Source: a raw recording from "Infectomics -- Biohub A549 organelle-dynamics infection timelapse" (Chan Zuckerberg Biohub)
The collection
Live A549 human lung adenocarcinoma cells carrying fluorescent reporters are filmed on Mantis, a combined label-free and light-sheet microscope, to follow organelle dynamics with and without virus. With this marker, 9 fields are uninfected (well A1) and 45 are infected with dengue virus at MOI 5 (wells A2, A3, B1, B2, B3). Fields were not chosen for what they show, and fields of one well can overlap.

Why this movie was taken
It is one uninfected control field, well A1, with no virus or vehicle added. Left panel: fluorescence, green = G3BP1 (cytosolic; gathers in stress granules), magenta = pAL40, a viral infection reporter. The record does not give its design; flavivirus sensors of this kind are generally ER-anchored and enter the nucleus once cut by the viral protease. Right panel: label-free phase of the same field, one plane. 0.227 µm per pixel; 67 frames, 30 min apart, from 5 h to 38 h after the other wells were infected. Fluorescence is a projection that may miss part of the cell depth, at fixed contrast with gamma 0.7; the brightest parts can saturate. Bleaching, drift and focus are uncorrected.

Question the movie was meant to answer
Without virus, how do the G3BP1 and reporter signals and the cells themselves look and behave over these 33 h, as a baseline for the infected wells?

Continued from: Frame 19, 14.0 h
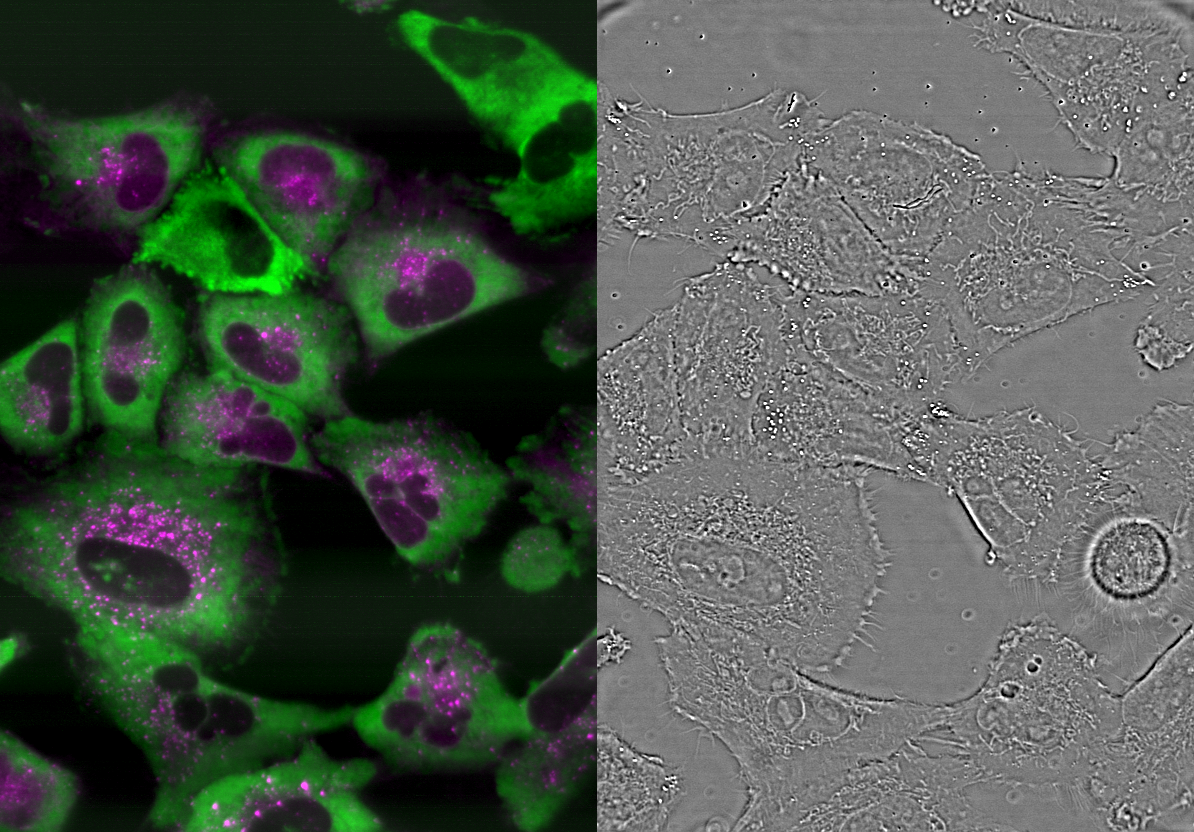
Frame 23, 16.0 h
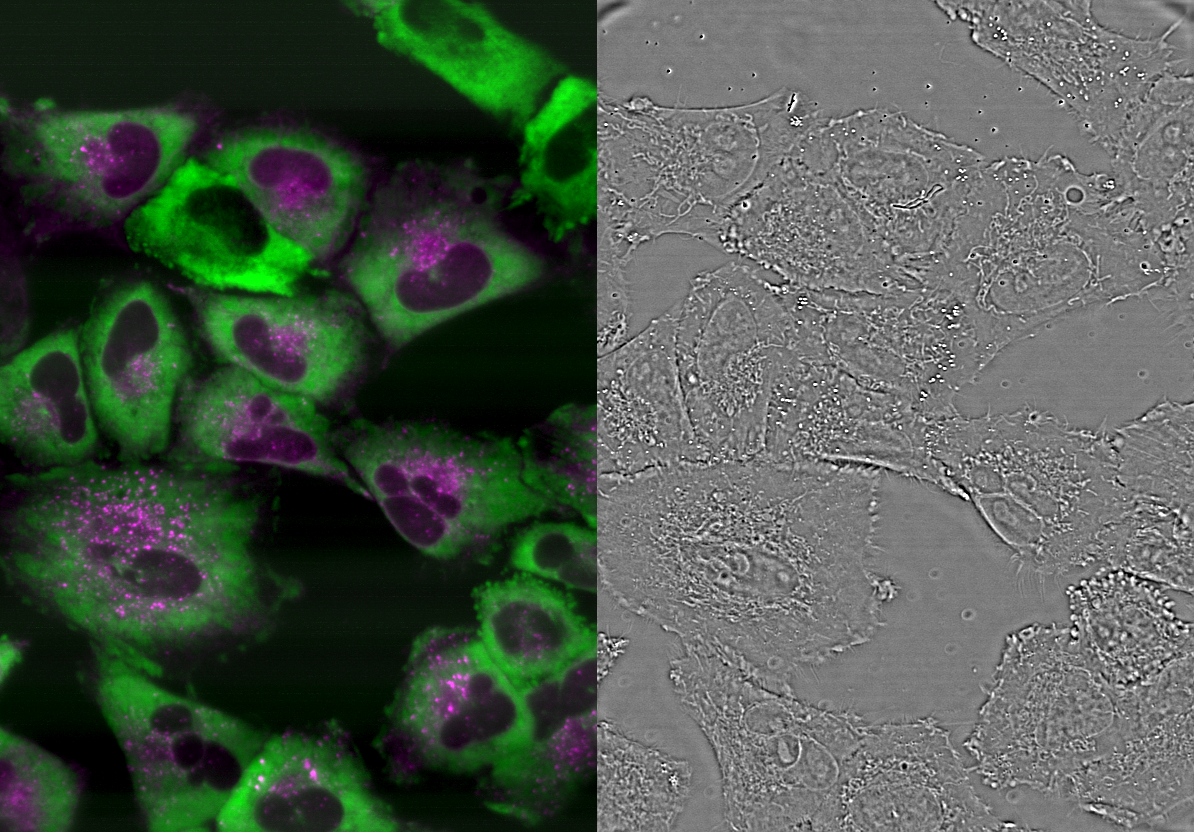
The rounded cell right of the gap has completed mitosis, confirming last note's reading. By 14.5 h two small, heavily blebbed daughters sit side by side, and G3BP1 is again excluded from a nucleus in each as envelopes reform. The upper daughter loses most of its blebs by 15.0 h, whereas the lower stays thick-edged and blebbed at 16.0 h, so they readhere at different rates. The lower nucleus swells, probably as chromatin decondenses and nuclear import resumes. pAL40 dots remain over it, a mimic of nuclear activation that division itself can create. Neither daughter forms G3BP1 granules.

The once-vacuolated cell withdraws its contact with its three-lobed neighbour, loses its vacuoles and spreads beside the daughters. At the lower edge, a strong expresser raises a curled, G3BP1-rich ruffle at 15.0 h that is gone by 15.5 h.

In the largest cell, pAL40 puncta and G3BP1 increasingly cover one end of the nucleus, probably because its groove opens or cytoplasm moves over it.

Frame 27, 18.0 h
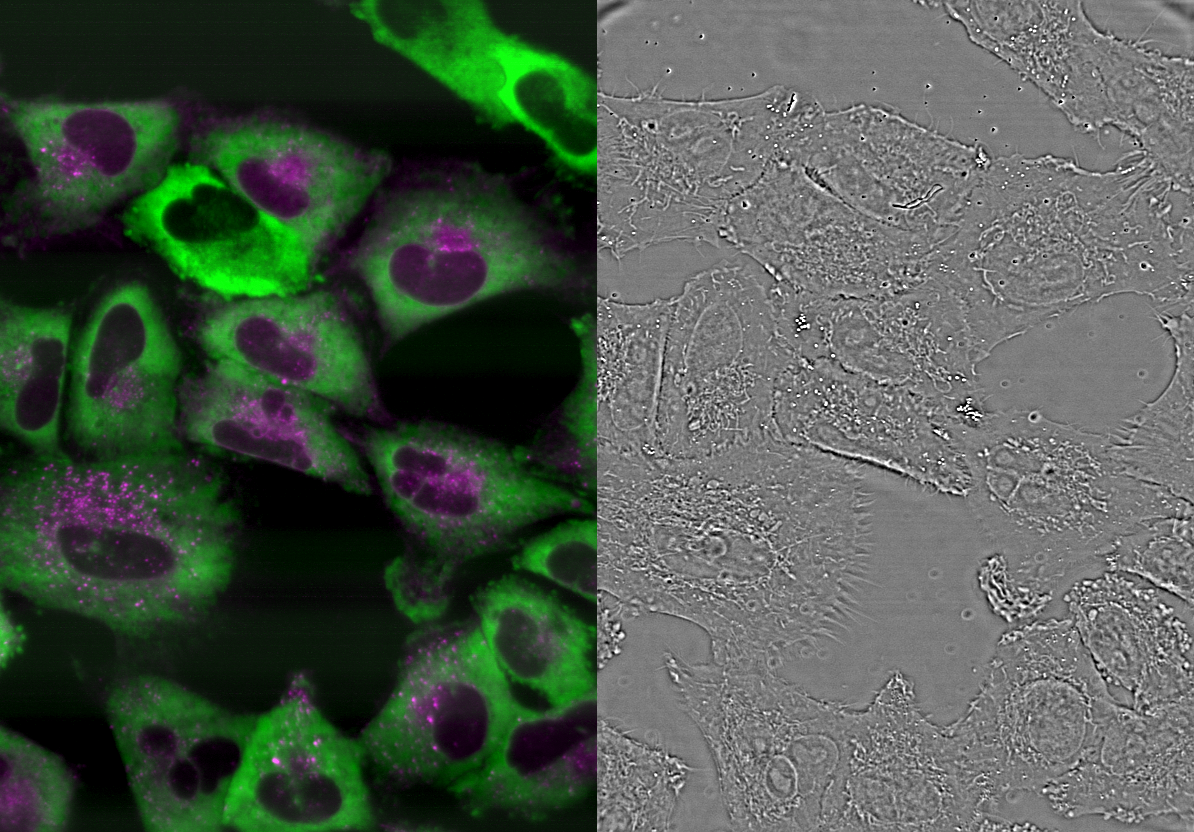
The largest cell is pulling its gap-side margin back again. By 17.5 h it trails a fringe of retraction fibres, which lengthens by 18.0 h, as expected when the edge contracts faster than its adhesions release. The covered end of its nucleus reappears from 17.0 h and is clear by 18.0 h, with only the small streaks left, favouring cytoplasm moving over it rather than a lasting change.

The lower-edge strong expresser shoots out a narrow process by 16.5 h, tipped with G3BP1-rich ruffles and carrying pAL40 puncta into its shaft. Most of it collapses to a short cone by 17.0 h, so it probably lacked stable adhesion. By 18.0 h the multilobed cell across the gap extends a curled ruffle, and its nuclear lobes ring the pAL40 cluster. The once-vacuolated cell's nucleus goes from lobed to round, so lobing is reversible or depends on viewing angle.

The lower daughter loses many nuclear-overlying pAL40 dots, supporting a transient post-mitotic mimic. G3BP1 remains free of clear granules.

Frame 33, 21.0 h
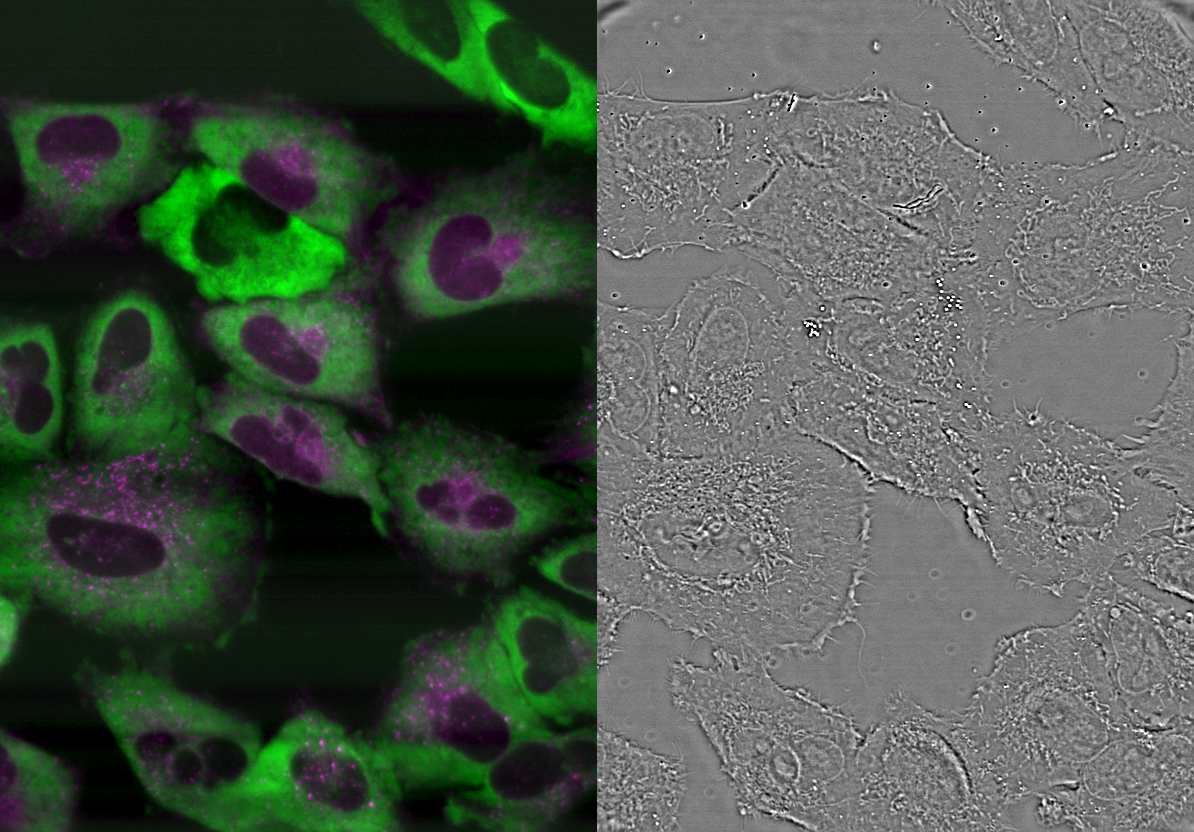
The cell right of the cluster turns its nucleus and pAL40 cluster together, by roughly a quarter turn. Most of the turn is done by 19.0 h, and the cluster stays in the nuclear indentation throughout. This coupling supports a perinuclear centrosome–Golgi association, though pAL40 alone cannot identify the compartment.

The largest cell reverses again. Its retraction fringe persists through 19.5 h, then by 20.0 h a thin, ruffle-edged lamella spreads over that ground, and by 21.0 h it forms a broad, rounded front. Its pAL40 puncta stay about as numerous (roughly 200) and dim only slightly, so the flattening does not disperse them. The multilobed cell's ruffle across the gap collapses by 19.0 h, so protrusions remain short-lived.

The lower-edge strong expresser briefly re-extends its cone at 20.0 h, then draws it in. The pAL40 puncta overlying its nucleus about double by 20.5 h without visible division, so mitosis is not required for puncta to gather over a nucleus.

No cell visibly divides or dies, and G3BP1 still forms no clear granules.

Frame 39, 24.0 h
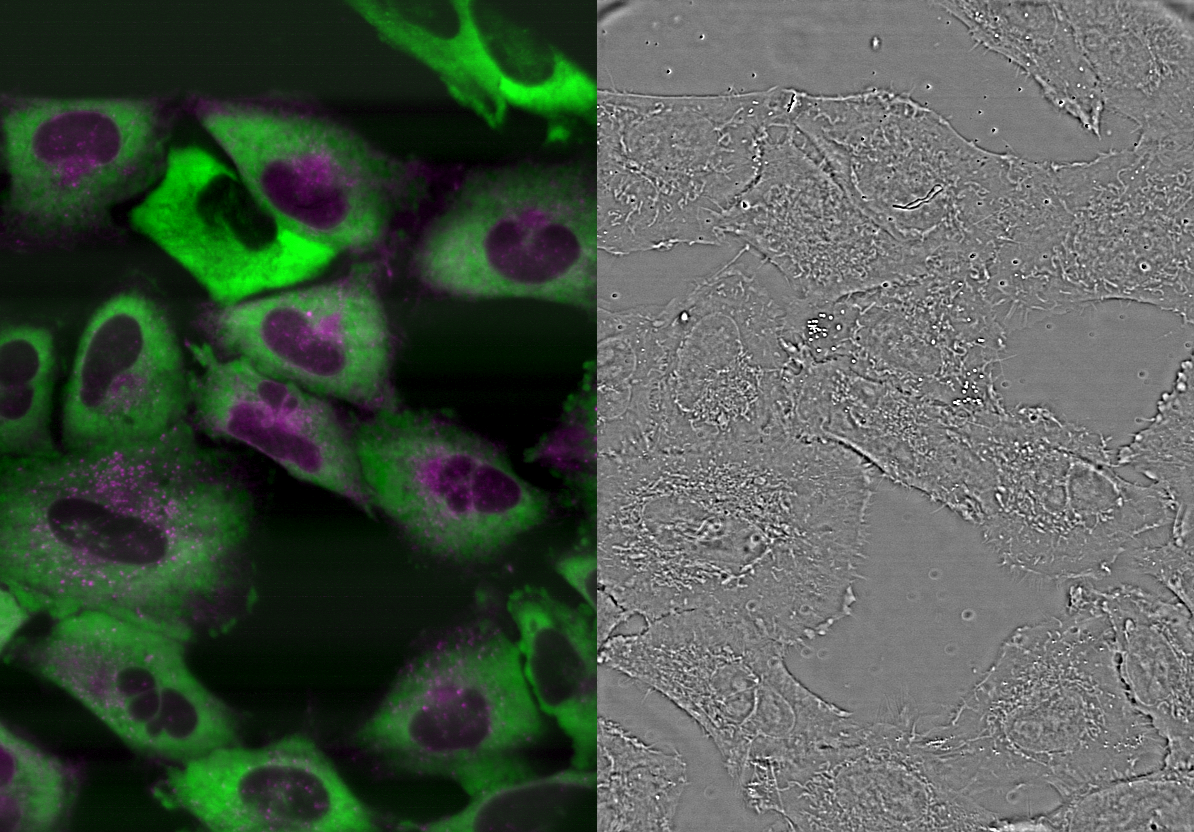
The cell right of the cluster turns its nucleus and pAL40 cluster back together, from facing a free flank toward the upper edge, undoing its earlier turn. The return runs mainly from 22.0 to 23.5 h, with the cluster still at the nuclear indentation, as expected if motors pull on a linked centrosome and nucleus; its reversibility suggests the nucleus swings rather than spins steadily.

The lobed-nucleus cell at the lower edge migrates beneath the largest cell. It raises a curled, G3BP1-rich ruffle at 23.5 h, then by 24.0 h spreads into the space there and draws away from the strong expresser. The multilobed cell above the central gap withdraws its gap-side tail and ruffles at its opposite end, suggesting reversed polarity.

The lower-edge strong expresser's nuclear-overlying puncta halve by 22.0 h but return by 23.0 h, so they come and go as vesicles move. The bright spots beside its nucleus at 21.5–22.0 h are pAL40 puncta, nearly all without matching G3BP1 enrichment, and are not stress granules. Several cluster nuclei retain faint, diffuse pAL40. No division or death is visible.

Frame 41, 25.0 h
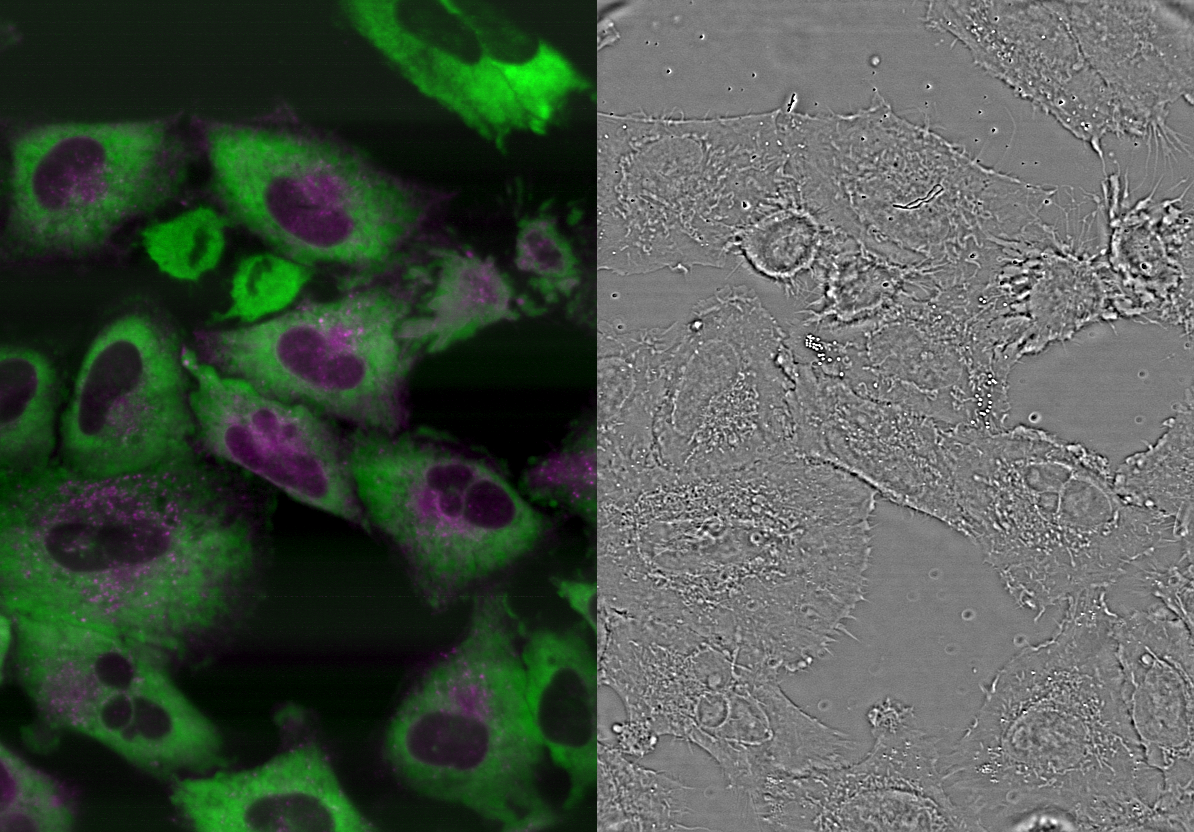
Two neighbouring cells divide almost together: the upper cluster's strong G3BP1 expresser and the cell to its right whose nucleus had been turning. By 24.5 h G3BP1 has flooded both nuclear spaces. In the strong expresser it leaves only a narrow dark band across the cell, probably a metaphase plate, and by 25.0 h two compact daughters lie apart along the mother's long axis, as expected for a spindle aligned with cell shape. Their curved G3BP1-poor zones are probably chromatin or nuclei re-forming.

The right-hand cell rounds further, and its pAL40 cluster breaks into scattered puncta, consistent with mitotic dispersal of a Golgi-associated compartment. Its two daughters are already heavily blebbed and ruffled, one spreading a broad lobe toward the cluster. pAL40 overlies both daughters' centres, repeating the post-mitotic mimic of activation. Even the strongest expresser passes through mitosis without clear G3BP1 granules.

Below the gap, a cell extends a process toward its multilobed neighbour. At the lower edge the rim of another refractile, rounded cell shows at 24.5–25.0 h; it lies too far outside the field to call mitosis.

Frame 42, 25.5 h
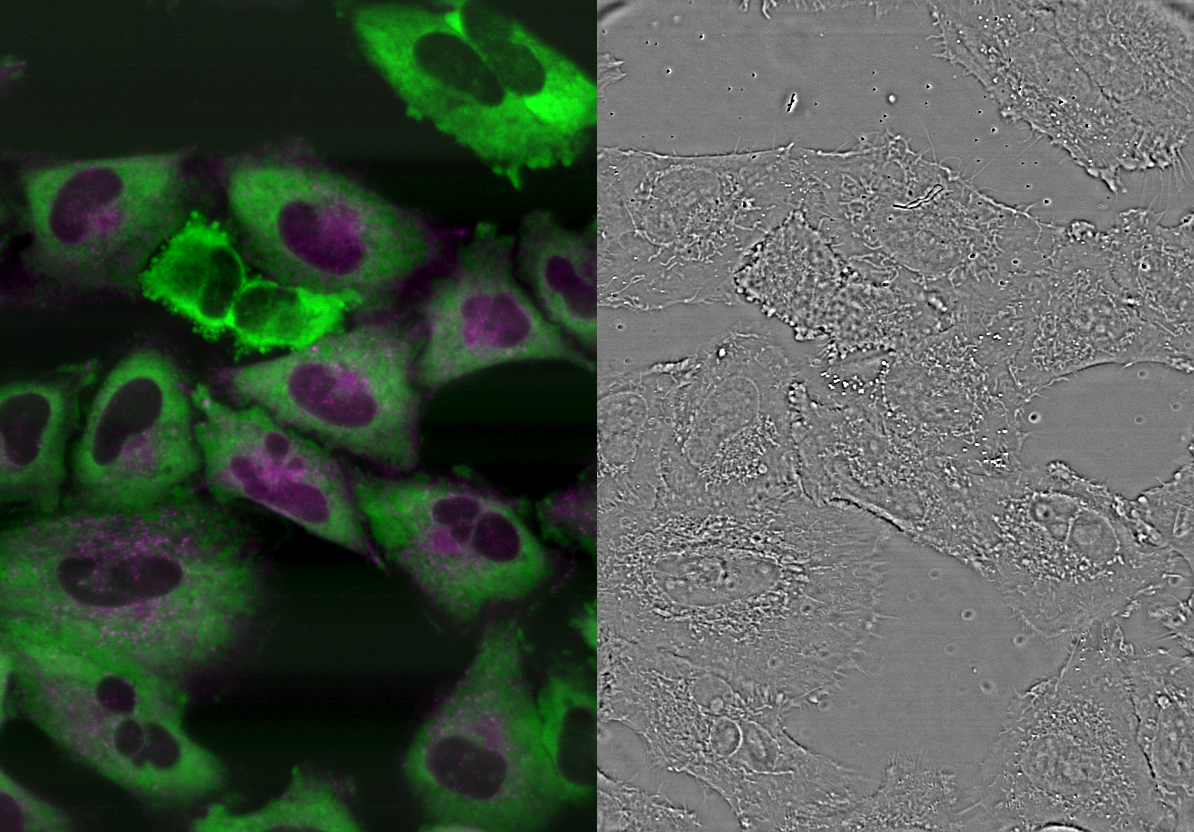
Both new pairs of daughters are returning to interphase, which confirms the divisions in my last note. In the strong expresser's daughters, the narrow, curved G3BP1-poor zones have swollen within half an hour into large oval nuclei, as expected when re-formed envelopes import protein and chromatin decondenses. These daughters broaden and meet along a shared border, with their nuclei beside it. Their edges are still heavily blebbed, and the bright knobs there are probably thick cytoplasm rather than stress granules.

The right-hand daughters readhere faster: they lose almost all their blebs and ruffles, flatten and show G3BP1-outlined nuclei. One nucleus is indented and still overlain by pAL40, whereas its sister's is bean-shaped and much clearer. The post-mitotic mimic of activation thus differs between sisters, and probably depends on where puncta gather as the Golgi region reassembles.

G3BP1 elsewhere stays diffuse, with no clear granules.

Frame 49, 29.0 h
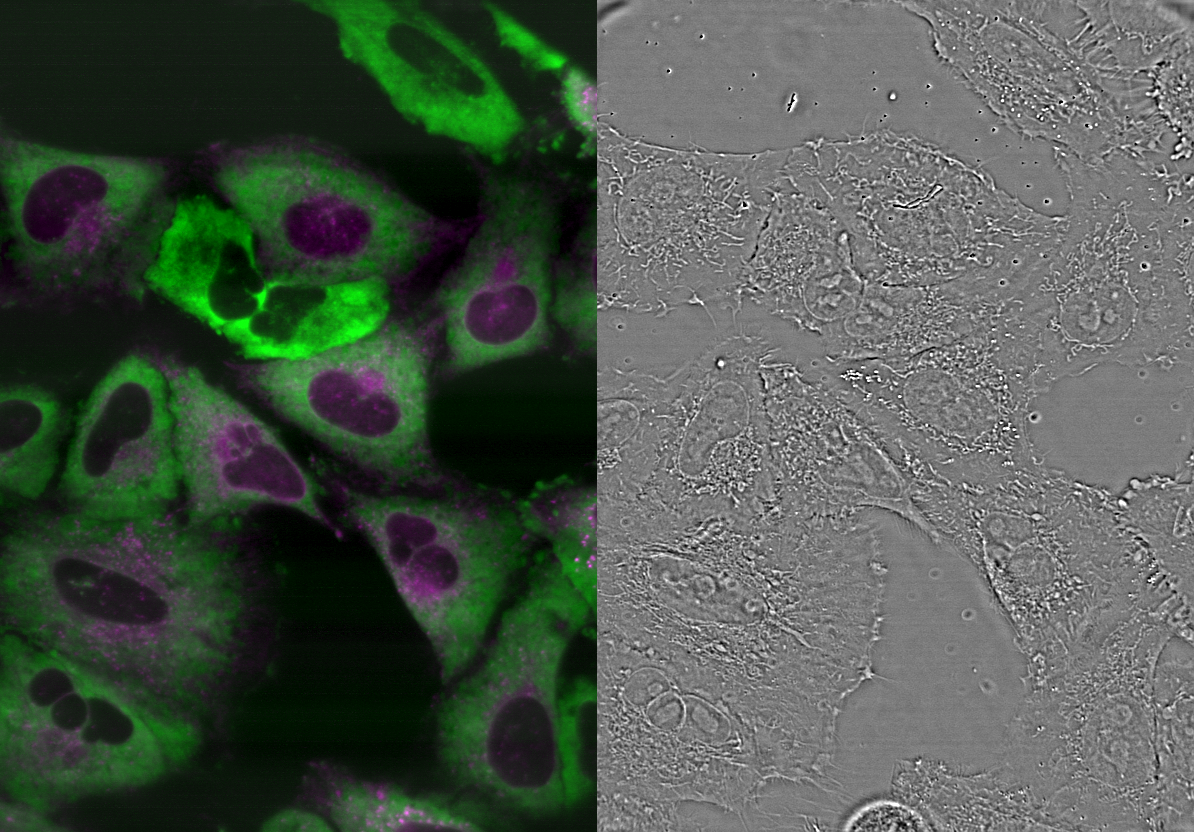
The newly divided cells are finishing their return to interphase, at different rates. The strong expresser's daughters lose most blebs by 27.0 h and are smooth and spread by 29.0 h, far later than the right-hand pair. Their nuclei stay beside the shared border, one becoming deeply indented. As their edges flatten, G3BP1 becomes smooth, supporting thick blebs over granules.

In the right-hand daughter with pAL40 over its nucleus, the puncta shift to one side at 26.5 h, then form a compact cluster above a clearer, oval nucleus by 28.0 h. This probably reflects Golgi-region reassembly, so this mimic lasted about two to three hours after division. The cell elongates toward the upper edge with the cluster ahead of its nucleus, as in many migrating cells.

Right of the central gap, the three-lobed cell draws into a wedge and its pAL40 cluster moves around the nuclear lobes. At the lower edge, a cell becomes a refractile sphere by 29.0 h; mitosis is likely but unproven.

